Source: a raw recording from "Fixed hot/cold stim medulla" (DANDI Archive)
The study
Live larval zebrafish are imaged while the water flowing past them is warmed and cooled, to ask how neurons of the medulla represent hot and cold. Planes are recorded one after another, each with its own run of the temperature sequence.

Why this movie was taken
It is one recording of many, plane index 7 of fish 71 (6 days post fertilisation, nac -/-; Elavl3-H2B:GCaMP6s), not chosen for its content. The plane is aimed at the medulla but may include neighbouring regions. H2B:GCaMP6s sits in neuronal nuclei; each small spot is a nucleus, brighter when its neuron is active. One grey panel, 0-1068 s, 171 frames, each a 6.3 s average of 15 raw frames, so faster events are blurred; 0.893 µm per pixel. Approximate temperatures: 25.4 °C until 53 s; cooling to 22 by 78-88 s; 24.8 at 120-152 s; 28.6 at 174-207 s; about 31.5 at 234-315 s; cooling to 20.2 by 511 s; warming to 25.6 by 639 s; 30.5 at 680-752 s; cooling to 20.2 by 982 s; 27.0 by 1036 s; 26.9 at the end. Contrast is fixed; motion and bleaching are uncorrected. Speckle is photon noise, focus may drift, and orientation may be rotated or mirrored.

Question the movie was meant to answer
Does the fluorescence of nuclei in this plane change with water temperature, and if so where and when?

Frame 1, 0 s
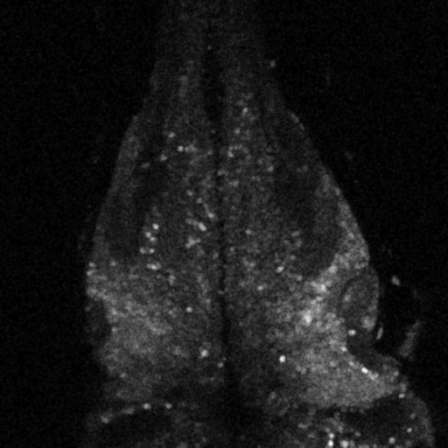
This is the hindbrain of a larval zebrafish, seen in a horizontal plane with neurons on both sides of the midline. The tissue tapers toward what is probably the spinal cord, so the medulla would fill the middle. The broad, densely nucleated end is probably rostral hindbrain, perhaps including cerebellum, with midbrain beyond it. Dim lateral areas are probably neuropil, where axons and dendrites exclude the nuclear label.

When a neuron fires, calcium enters and spreads to its nucleus, where H2B:GCaMP6s brightens and then fades over seconds. In other work on larval fish, trigeminal and other somatosensory neurons detect skin temperature and feed hindbrain circuits that adjust swimming. The experiment asks whether these neurons follow warmth, cold or the direction of change, since a level-coding cell and a rate-coding cell would peak at different times.

At about 25.4 °C, before any change, most medullary nuclei are dim, while a sparse set is bright, including clusters on one side of the midline and a few isolated cells. These may be tonically active or simply express more indicator; one frame cannot separate the two. The brighter rostrolateral tissue likewise probably owes much to dense packing, and left-right differences may reflect a tilted plane.

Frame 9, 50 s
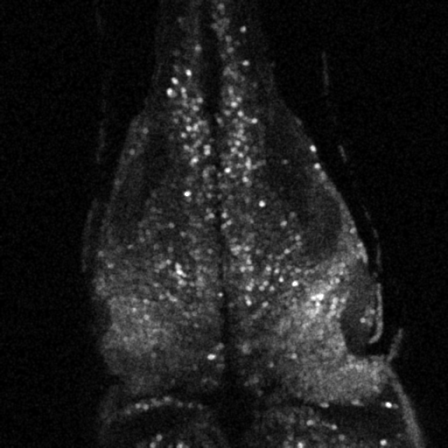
Neurons in the caudal medulla and toward the spinal cord have just become active together. At 44 s only a modest group there was bright, but by 50 s many nuclei in paired columns beside the midline shine, with more scattered through rostral medulla. Such a sudden, two-sided recruitment suggests a swim or struggle, with motor and premotor neurons firing together. The tail is not seen, but the neuropil and lateral outlines are unchanged across the step, so a new plane is an unlikely cause. A temperature response is unproven: cooling begins at about 53 s, so this averaged frame may just touch its onset.

Before this, from about 19 to 44 s, activity was fairly steady at constant temperature, with a caudal cluster and two lateral arcs of bright nuclei. Some arc nuclei are dimmer at 50 s, either less active or out of focus.

The tissue settled into a different depth over the first 19 s or so, making the first frame a poor baseline. The one-sided clusters noted then probably reflected the optical plane, since the later arcs are bilateral.

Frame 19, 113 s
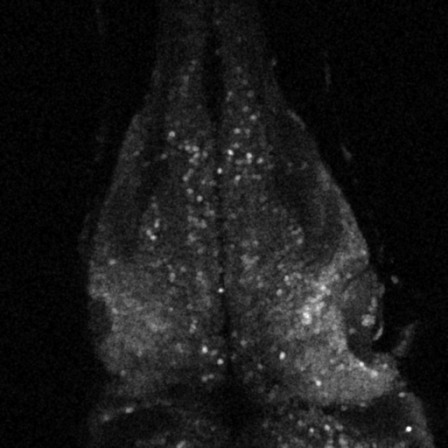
Cold water recruits rostral hindbrain neurons on both sides. At 63-69 s the caudal burst has faded, as expected once firing stops and nuclear calcium clears. By 75 s, during the steepest cooling, many nuclei in the lateral arcs and the dense rostrolateral tissue brighten, along with some in midbrain; they peak near 22 °C at 82 s and fade from 94 s as the water rewarms.

This fits a cold-evoked response, perhaps from sensory input relayed into hindbrain. The fade is largely complete by 107 s while the outlines still match, so it is probably a real loss of drive during rewarming. One trial cannot exclude a swim or arousal that happened to coincide. One isolated medullary nucleus beside the midline brightens at 50 s, only partly fades by 63-69 s and is fully bright again from 75 to 88 s. It therefore joined both events and is not purely cold-driven.

Between 107 and 113 s the optical plane steps to a new depth, changing the lateral tissue outlines and the midbrain, so nuclei at 113 s cannot be compared one by one with those before it.

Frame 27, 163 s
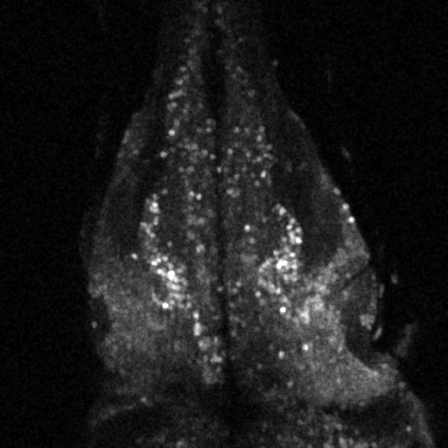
Neurons in both hindbrain arcs are now strongly active together as the water warms through about 27 °C. From 113 to 138 s, near 24.8 °C, the hindbrain stayed mostly quiet. A two-sided arc group brightened at 144 s, before warming, peaked at 151 s and had largely faded by 157 s. By 163 s both arcs shine densely, joined on one side by a paramedian chain of nuclei in rostral hindbrain and a caudal medullary column.

The abrupt recruitment could be a response to warmth or to the warming rate, or a swim provoked by either; the one-sided groups may reflect a turn. But the 144-151 s event began at steady temperature and shows these regions can also activate without a temperature step. A bright midbrain nucleus dims at both 144 and 163 s, so the tissue probably moved in each event, as in a swim. The lateral outlines stay close to those of 113 s, so refocusing is unlikely to explain the whole gain.

The arcs also brightened at the cold trough, though at another depth and perhaps in other cells, leaving temperature change or arousal as candidates.

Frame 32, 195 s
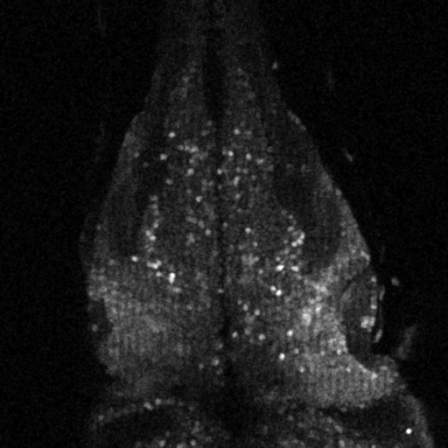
Arc neurons settle to a raised level of activity as the water holds at 28.6 °C, after the peak of the warming burst has passed. Many arc nuclei, the caudal medullary column and the one-sided paramedian chain had dimmed by 170-176 s, consistent with nuclear calcium clearing after a brief burst and with a response to the temperature change or a swim. The midbrain nucleus that dimmed at 163 s is bright again from 170 s, so the tissue probably moved during that event and refocusing may exaggerate the fall.

A large subset of arc nuclei stays bright through 195 s on both sides. At 24.8 °C, in a closely matching plane from 119 to 138 s, the arcs were much dimmer, and they now average roughly twice that brightness above background. High indicator expression alone cannot explain such a change, so a sustained warm response, or repeated swimming in warmth, is likely in these cells.

At 188 s a small rostral paramedian group fires on the side opposite the 163 s chain, then weakens by 195 s. With temperature steady, this is probably internally generated. In other work, a rostral hindbrain turning circuit alternates between sides [PMC4841782]; one switch here is only suggestive.

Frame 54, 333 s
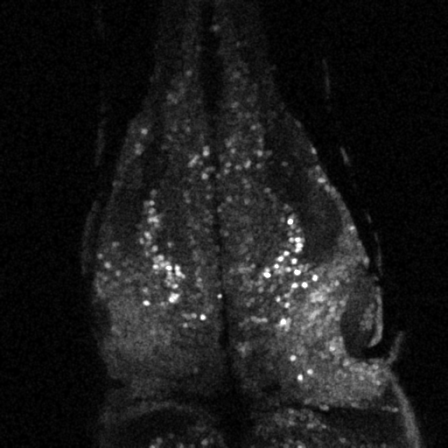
Neurons of both hindbrain arcs are strongly active through the hot period and remain bright as cooling begins. At 220 s the arcs were moderate; they brightened on both sides from 226 s, during the last of the warming, and peaked near 239 s at 31.5 °C. This is consistent with a heat or warming response, or a swim. The rostral paramedian group active at 188 s also flickered repeatedly on that same side between 214 and 239 s. Fewer arc nuclei were bright at 264 s. By 302-308 s the arcs shone densely again, still before cooling began at 315 s, so the drop in temperature did not start this activity.

However, the tissue changed depth between about 276 and 300 s while the water stayed hot, altering the ear-side outline and neuropil borders, and a bright midline nucleus appeared at 264 s and stayed. Part of the gain is therefore probably different cells entering focus. From 302 to 333 s the plane is steady, and there most arc nuclei hold their brightness, suggesting sustained or repeated firing, or high indicator expression. Since the water is still near 30.5 °C at 333 s, heat-level coding remains possible for some arc cells.

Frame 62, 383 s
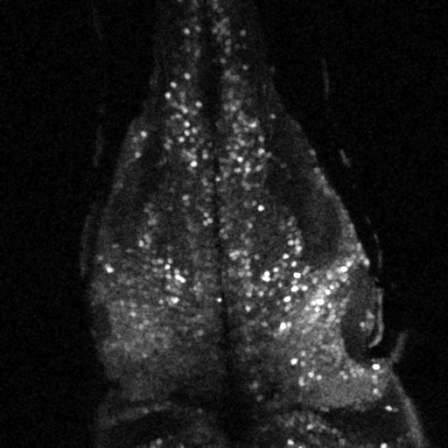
Caudal medullary neurons become steadily more active on both sides as the water cools from about 30.5 to 27 °C, while part of the hindbrain arcs loses activity. The paired columns beside the midline begin to brighten near 339-345 s, at about 30 °C, and climb through 383 s toward the spinal cord. Arc nuclei dip at 345 s, flash again at 352 s and then settle lower, mostly in their caudal limbs, while many rostral-limb cells remain bright. By 377-383 s rostrolateral neurons on one side brighten and the other side begins to follow.

The medullary build-up lasts more than 40 s, unlike the sudden burst at 50 s, so it fits a sustained response to falling temperature, or release from heat, better than one brief swim; repeated swims remain possible. With the water still above its starting temperature, absolute cold is an unlikely trigger. The fading arc cells could be losing heat-driven input.

The midline nucleus, neuropil borders and ear-side outline persist, arguing against a large shift, but midbrain nuclei change, so slow focal drift may contribute.

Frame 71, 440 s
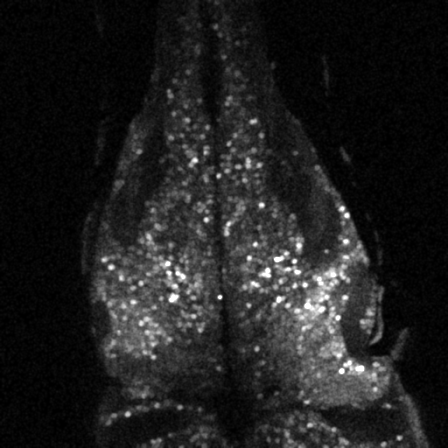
Rostrolateral hindbrain neurons become persistently active on both sides as the water falls from about 27 to 22 °C, while the caudal medulla quiets. One side had brightened first; the other fills in between about 383 and 408 s, and both stay bright to 440 s. This steady gain while the lateral outlines barely change makes a cold-related drive plausible, and the same tissue also lit up in the first cooling.

Brief bursts ride on this rise. At 408 s, near 24 °C, both arcs, rostrolateral tissue and medulla flare together, and by 440 s, near 22 °C, both arcs fill with bright nuclei again and dimmer ones appear through the medulla. Such abrupt recruitment could equally accompany a swim or arousal.

The paired caudal columns stay bright through 402-408 s but are weaker by 415 s, although fast cooling continues until about 431 s. This weakens simple cooling-rate coding there, unless those cells adapt or respond only over a limited range. Medullary and midbrain nuclei change together between 402 and 415 s, when the tissue also moves, so some gains and losses are probably different cells entering or leaving the plane, even though the midline nucleus persists.

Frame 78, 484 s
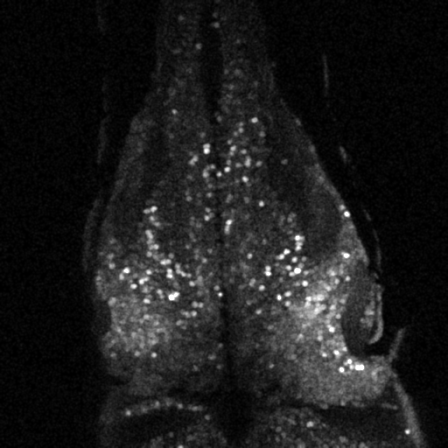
Rostrolateral neurons stay active on both sides as the water drifts from about 22 to 21 °C, while the arcs and medulla fire two brief, hindbrain-wide activations. The arc nuclei recruited at 440 s dim through 446 and 452 s although the water keeps cooling, so most of these are not simply reporting cold level. At 465 s a broader set fires on both sides, including both arcs, rostrolateral tissue and medulla back toward the spinal cord, then fades by 471 s. Smooth cooling producing such episodes suits swims or arousal, perhaps made more likely by cold. At 465 s the midline nucleus dims and a rostrolateral cluster changes its pattern, then largely recovers, so the tissue probably moved; that fits a swim but may also inflate the apparent recruitment.

A population outlasts the bursts. Many rostrolateral nuclei remain well above their level in the heat throughout, and caudal medullary nuclei beside the midline and cells in the arcs' caudal limbs stand out from 471 to 484 s. These are better candidates for sustained cold-related firing, though a slight depth change could also have brought some into focus.

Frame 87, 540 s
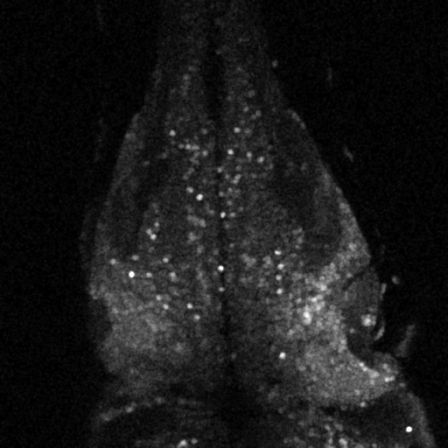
Rostrolateral neurons hold their activity on both sides through the coldest water and begin to lose it only as rewarming starts. They stay bright from 484 to 515 s, near 20.3 °C, and dim at 521 s, one step after the 511 s turn and before the plane changes. That timing fits cold-level drive, although it covers only one frame.

The arcs change less: some nuclei fade between 484 and 503 s, more clearly on one side, while others hold. Adaptation or clearing of calcium from the 465 s burst would explain the partial loss. The caudal medullary nuclei beside the midline largely hold their brightness through 521 s, so they also remain candidates for cold-level coding, although high indicator expression would look the same.

Around the turn to warming, scattered rostrolateral and arc cells brighten at 515 s, and at 521 s a rostral paramedian pair flashes on one side, then fades. These may be spontaneous or movement-related.

By 528 s, and more by 540 s, medullary and midbrain patterns and the ear-side outline change, so the plane has shifted. The further dimming therefore cannot be credited to warming.

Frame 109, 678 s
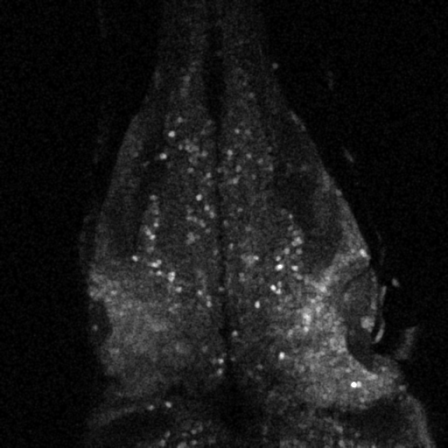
Neurons of both hindbrain arcs become active again as fast warming carries the water above its starting temperature. The arcs dim slightly and then stay quiet from 540 to 641 s while the water warms from about 22.5 to 24.5 °C by 566 s and drifts to 25.6 °C. At 647 s, near 26.5-27 °C, many arc nuclei brighten on both sides, with a rostral paramedian cluster on one side; at 660 s, near 28 °C, the arcs peak and the paramedian activity switches to the other side. The first warming recruited a similar set at about the same temperature, so the repeat strengthens a warmth- or rate-related drive, direct or through swimming. The change of side fits alternating turns, though the tail is unseen.

By 666-678 s, near 30 °C, the paramedian cells have faded, while many arc cells stay well above their 25 °C level in a similar plane, so heat-level coding remains possible. A bright midbrain nucleus disappears between 635 and 653 s, so a focus shift may inflate the gain.

Some caudal medullary nuclei bright at 540 s remain bright at 678 s; these now look more like tonically active or high-expressing cells than cold-level coders.

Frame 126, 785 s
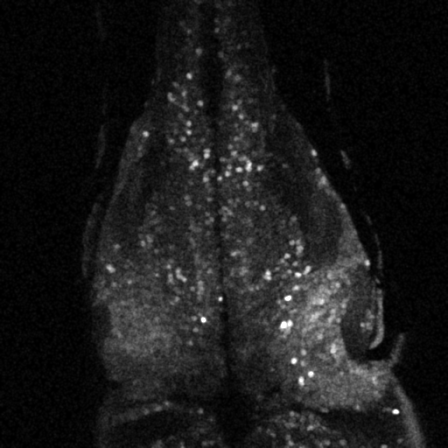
Cooling again coincides with growing activity in the caudal medulla, as in the first descent from heat. While the water holds at about 30.5 °C, arc nuclei flare repeatedly, with peaks at 685, 704 and 723 s, and stay raised through 735 s. Rostral paramedian cells fire on one side at 685 s and then repeatedly on the other from 704 to 735 s, consistent with alternating turns at steady temperature. The arcs weaken by 748 s, before the temperature falls, so they do not simply report heat level; adaptation or fewer swims could explain it.

By 766 s, just after cooling begins, the arcs brighten, one more than the other, and paired medullary nuclei appear. By 785 s, near 28.7 °C, the arcs have dimmed, more on one side, while the medullary columns strengthen toward the spinal cord.

The repeat supports a medullary response to falling temperature or release from heat, perhaps through swimming. However, the optical plane changes between about 754 and 766 s, returning to the depth seen in the first long descent. The step at 766 s is therefore partly a change of cells; the growth from 773 to 785 s, in a steady plane, is better evidence of activity.

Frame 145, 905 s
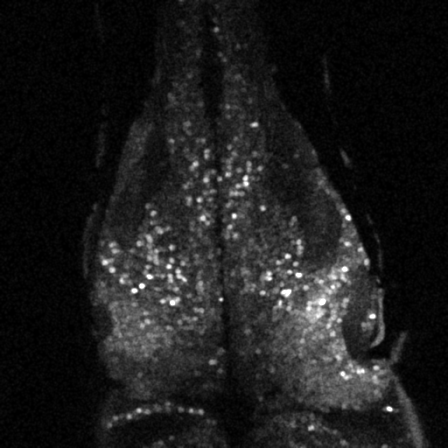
Rostral hindbrain neurons become active on both sides by 905 s, as the water cools through about 24 °C, close to where the arcs flared at 408 s in the first long descent. At 886 s the arcs were moderate; they brighten from 898 s, and by 905 s both shine densely, with new medullary nuclei beside the midline. The repeat strengthens a cold-related drive, possibly through cold-evoked swimming, since the earlier arc bursts faded within seconds. Rostrolateral nuclei instead climb gradually on both sides from about 860 s, near 25.5 °C, in a steady plane, which fits a sustained response to cold better than a single swim.

The caudal medullary columns stay bright from 804 to 867 s, then weaken toward the spinal cord by 892-905 s while cooling continues, again at roughly 25-24 °C. That fits a response limited to a temperature range, or adaptation.

The arcs also reactivated at 804 s, alongside the columns, then subsided gradually by 842-867 s, so the opposition between arcs and medulla noted at 785 s is not clean.

The midline nucleus and ear-side outline persist, but a row of midbrain nuclei emerges gradually on one side; whether that is cold-related activity or focal drift is unclear.

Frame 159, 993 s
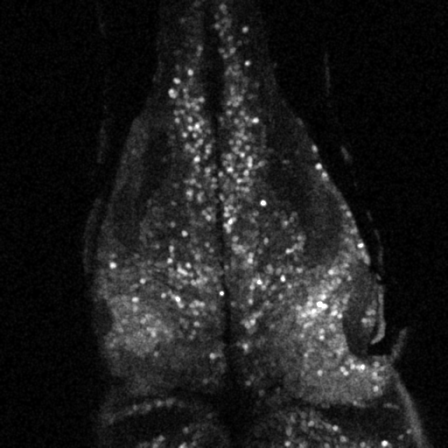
Neurons of the caudal medulla fire on both sides at the end of the cold period, with paired columns lit toward the spinal cord. The columns stayed dim through 980 s, at 20.2 °C, so cold alone did not recruit them. They brighten at 986 s, while the water is levelling near 20.4 °C and before fast warming begins at about 991 s, and are brighter at 993 s. A swim or struggle, as at 50 s, therefore fits better than a response to abrupt warming, and it weakens the idea that these cells respond only to falling temperature or release from heat. At 993 s the midline nucleus and an isolated medullary nucleus move caudally together by about 2 µm, which also fits a swim, while the lateral outlines still match.

Rostrolateral neurons held their activity on both sides through the cold until 980 s, then dimmed at 986 s. The arcs fell from their 905 s peak by 917-923 s; one arc rebounded at 930-936 s, suggesting lateralised, perhaps turn-related activity, and both flared at 968 s before fading. Mid-medullary nuclei beside the midline stayed bright in a fairly stable plane through 980 s. With the rostrolateral cells they remain candidates for cold-level coding, though tonic firing or high expression could look similar in the medullary group.

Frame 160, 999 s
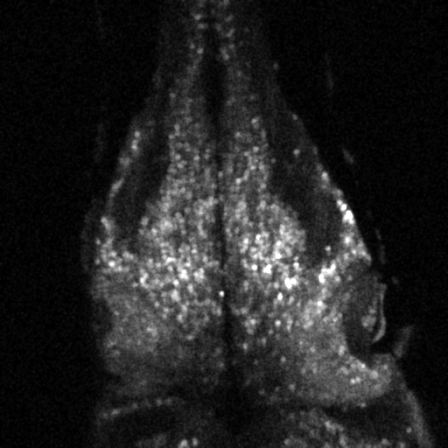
Neurons through the medulla and both hindbrain arcs become broadly active, about 8-14 s into fast rewarming and with the water still only near 22-23 °C. In one 6 s step, dense nuclei fill formerly dim medulla out to a sharp neuropil border, and rows of nuclei brighten along both lateral edges. The caudal columns toward the spinal cord fade at the same time, so the activity now fills the medulla rostral to them.

Tissue movement accompanies the burst. The brain has been sliding caudally since 986 s, and the ear-side outline is now between the two depths seen during the recording. Some cells have therefore changed, including an isolated bright medullary nucleus that disappears, and part of the columns' fading may be loss of focus. But a change of depth alone is unlikely to produce this much signal, because neither depth has shown such a bright medulla before. In two neighbouring planes of the same fish, recorded separately, a similar medulla-wide burst occurs, once in each with no change of plane during cooling.

A struggle would explain both the movement and the two-sided firing; the caudal recruitment at 986-993 s may have been its beginning. Warming could have provoked it, but neither is seen directly.

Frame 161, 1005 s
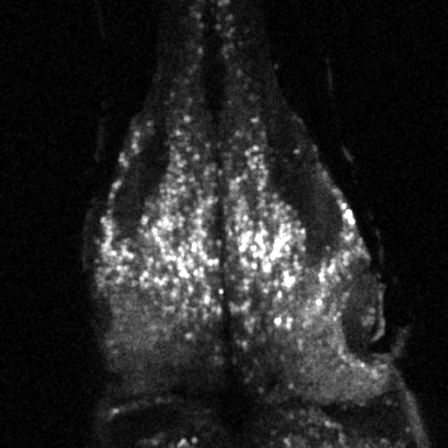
Neurons across the medulla and hindbrain become still more strongly active on both sides as the water warms rapidly through about 24 °C. The midline nucleus, neuropil borders, lateral rows and several bright nuclei on each side can be matched to 999 s, so this further rise is mainly calcium still building up in nuclei rather than a new set of cells. Many medullary nuclei brighten within that framework, some forming oblique chains, while the columns toward the spinal cord stay dim. In other work, hindbrain neurons form repeated columns ordered by structure and function [PMC4978520], so these chains may be such groups.

The burst fits continued firing or calcium accumulation during a struggle; fast warming may have triggered it. Warm level is an unlikely trigger, since the water remains below its starting temperature, and warming is not required, since similar medulla-wide bursts occurred during cooling in neighbouring planes of this fish. The match is imperfect: midbrain detail changes, and tissue settling after movement may have sharpened nuclei blurred at 999 s, exaggerating the rise.

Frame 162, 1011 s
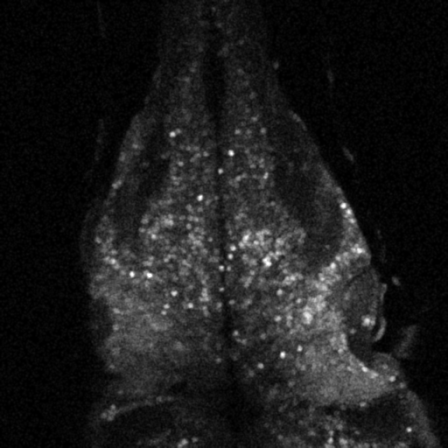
Most neurons across the medulla and hindbrain lose their signal in one 6 s step, although the water is still warming fast, through roughly 25 °C. The dense oblique chains and the lateral rows fade on both sides, more completely on one. A sustained response to warming rate is therefore hard to support for these cells. A brief burst, perhaps during a struggle, followed by calcium clearing would fit. In medial medulla about 70% of the excess signal goes; in a neighbouring plane of this fish a similar burst lost about 60% in the same time without any change of outline, so clearing could account for most of the fall.

The plane also completes its shift. The ear-side outline changes, several new nuclei line the midline, the former midline nucleus is much dimmer, and sparse, sharply bright nuclei appear where none stood out before. These may be tonically active or high-expressing cells newly in focus, rather than neurons recruited by warmth. The neuropil borders and some medullary patches still match, as expected if much of the dimming is real and the rest is refocusing.

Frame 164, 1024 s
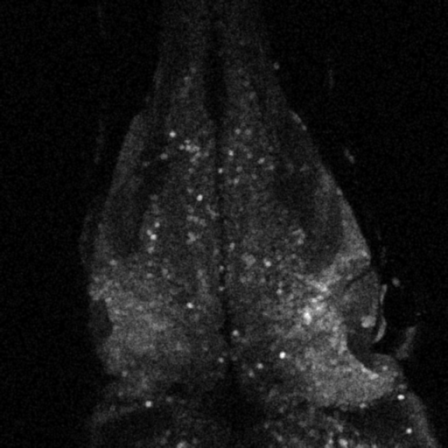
Medullary and hindbrain neurons continue to lose activity on both sides, as the water warms from about 24.5 °C to just over 26 °C and the warming slows. Most of the fall comes by 1018 s, when the mid-medullary patches and lateral rows have largely faded, and dimming continues more slowly to 1024 s. Several isolated medullary nuclei and one in the rostral tissue keep their positions and much of their brightness, and the lateral outlines now change little, so a slide or refocus does not explain the loss. Calcium clearing after a brief burst is therefore the best explanation, and sustained coding of warming rate is unlikely because most of the signal went while fast warming continued.

The persistent nuclei are probably tonically active or high-expressing, but others that were sharp at 1011 s have faded and so were either transient or left focus. On one side, a small caudal medullary cluster and a few nuclei beside the neuropil stand out by 1024 s. They could be warming-related, but new midbrain nuclei and a deepening notch in the rostrolateral outline suggest some remaining depth drift, which could reveal them.

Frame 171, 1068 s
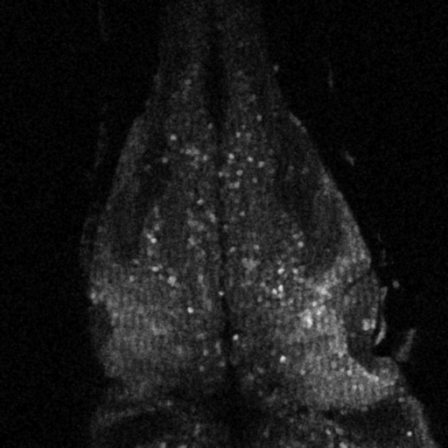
Neurons of both hindbrain arcs fire a brief burst just after warming ends, with the water near 27 °C and beginning to cool slightly. The arcs are quiet through 1030 s and only a few cells brighten by 1037 s. At 1043 s both arcs shine densely, with a strong one-sided rostral paramedian cluster, and by 1055 s most have dimmed. Similar sets fired near 27 °C in both earlier warmings, so this third occurrence strengthens a warmth-linked drive, probably through swimming or turning. The paramedian side is opposite to that at 163 s and the same as at 647-653 s, so the side is not fixed by warmth. The quick fall while the water cools by less than a degree argues against most cells simply reporting this level.

The tissue moved at 1043 s, since midbrain and isolated medullary nuclei faded then returned, so refocusing probably exaggerates the burst. But several arc nuclei, dim at 1037 s, stay bright at 1055 s in a closely matching plane and weaken by 1068 s, as calcium clearing predicts.

The nuclei beside the neuropil that I called possibly warming-related at 1024 s persist after warming stops, so tonic activity or high expression is likelier.

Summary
Larval zebrafish detect water temperature through sensory neurons, which in other work drive hindbrain circuits that adjust swimming. Here nuclear GCaMP6s reports hindbrain and medullary activity as slow calcium signals. Three slow patterns accompany temperature. Neurons of two lateral hindbrain arcs are quiet near 25 °C during warming and roughly twice as bright above background at 28.6-31.5 °C (176-264, 678-735 s), at one depth. Paired caudal medullary columns build up during both descents from heat (339-402, 773-867 s), then weaken near 25-24 °C. Rostrolateral neurons brighten on both sides in each cooling and stay bright in cold water (75-88, 383-515, 879-980 s). Brief bursts ride on these: in the arcs near 27 °C (163, 647-660, 1043 s) and in the cold (408, 440, 465, 905, 968 s), in the caudal medulla at 50 and 986-993 s, and across the whole medulla at 999-1005 s, largely gone within about 15 s. They probably accompany swims or struggles, which were not recorded.

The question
Yes, with a confound. Fluorescence follows temperature in arcs (heat), caudal medulla (cooling from heat) and rostrolateral hindbrain (cold), the last two repeating in both long descents and all three in neighbouring planes of this fish. But the recording alternates between two depths: one at 0, 113-276, 534-754 and 1011-1068 s, the other at 19-107, 302-521 and 766-993 s. Depth thus varies with recent temperature, so hot and cold periods often show different cells. Comparisons within one depth are sound; those across it are not. Even the resemblance of 0 and 1068 s is partly a matching plane. Activation also occurred at steady temperature (144, 188, 685 s). Whether cells encode level directly or through swimming is open; registered volumes and tail recordings are needed.

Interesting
1. Rostral paramedian neurons fire on one side at a time, mostly in warm water, and the side changes: one side at 163, 660 and 685 s, the other at 188, 214-239, 647-653, 704-735 and 1043 s. They could belong to a turning circuit whose side-switching speeds up with warmth in other work [PMC10171858]. Confidence is moderate that the sides alternate, low for turning. Record tail movements at faster frame rates, then silence one side.

2. The medulla-wide burst followed caudal medullary firing that began just before fast rewarming. Similar bursts in two neighbouring planes came in the first rewarming and again during late cooling, without a change of plane during cooling. It is probably a real, struggle-like event rather than a response to warming rate. Confidence is moderate. Repeat under paralysis with motor-nerve recording, and vary warming rate and starting temperature independently.

3. Rostrolateral neurons stay active near 20 °C on both sides, while the caudal columns have already weakened. They may carry cold level, perhaps toward cerebellum, and the columns the departure from heat. I am fairly sure of the timing, not the cause. Hold the water at several temperatures for minutes, approached from above and below, with a calcium-insensitive nuclear marker to track depth.

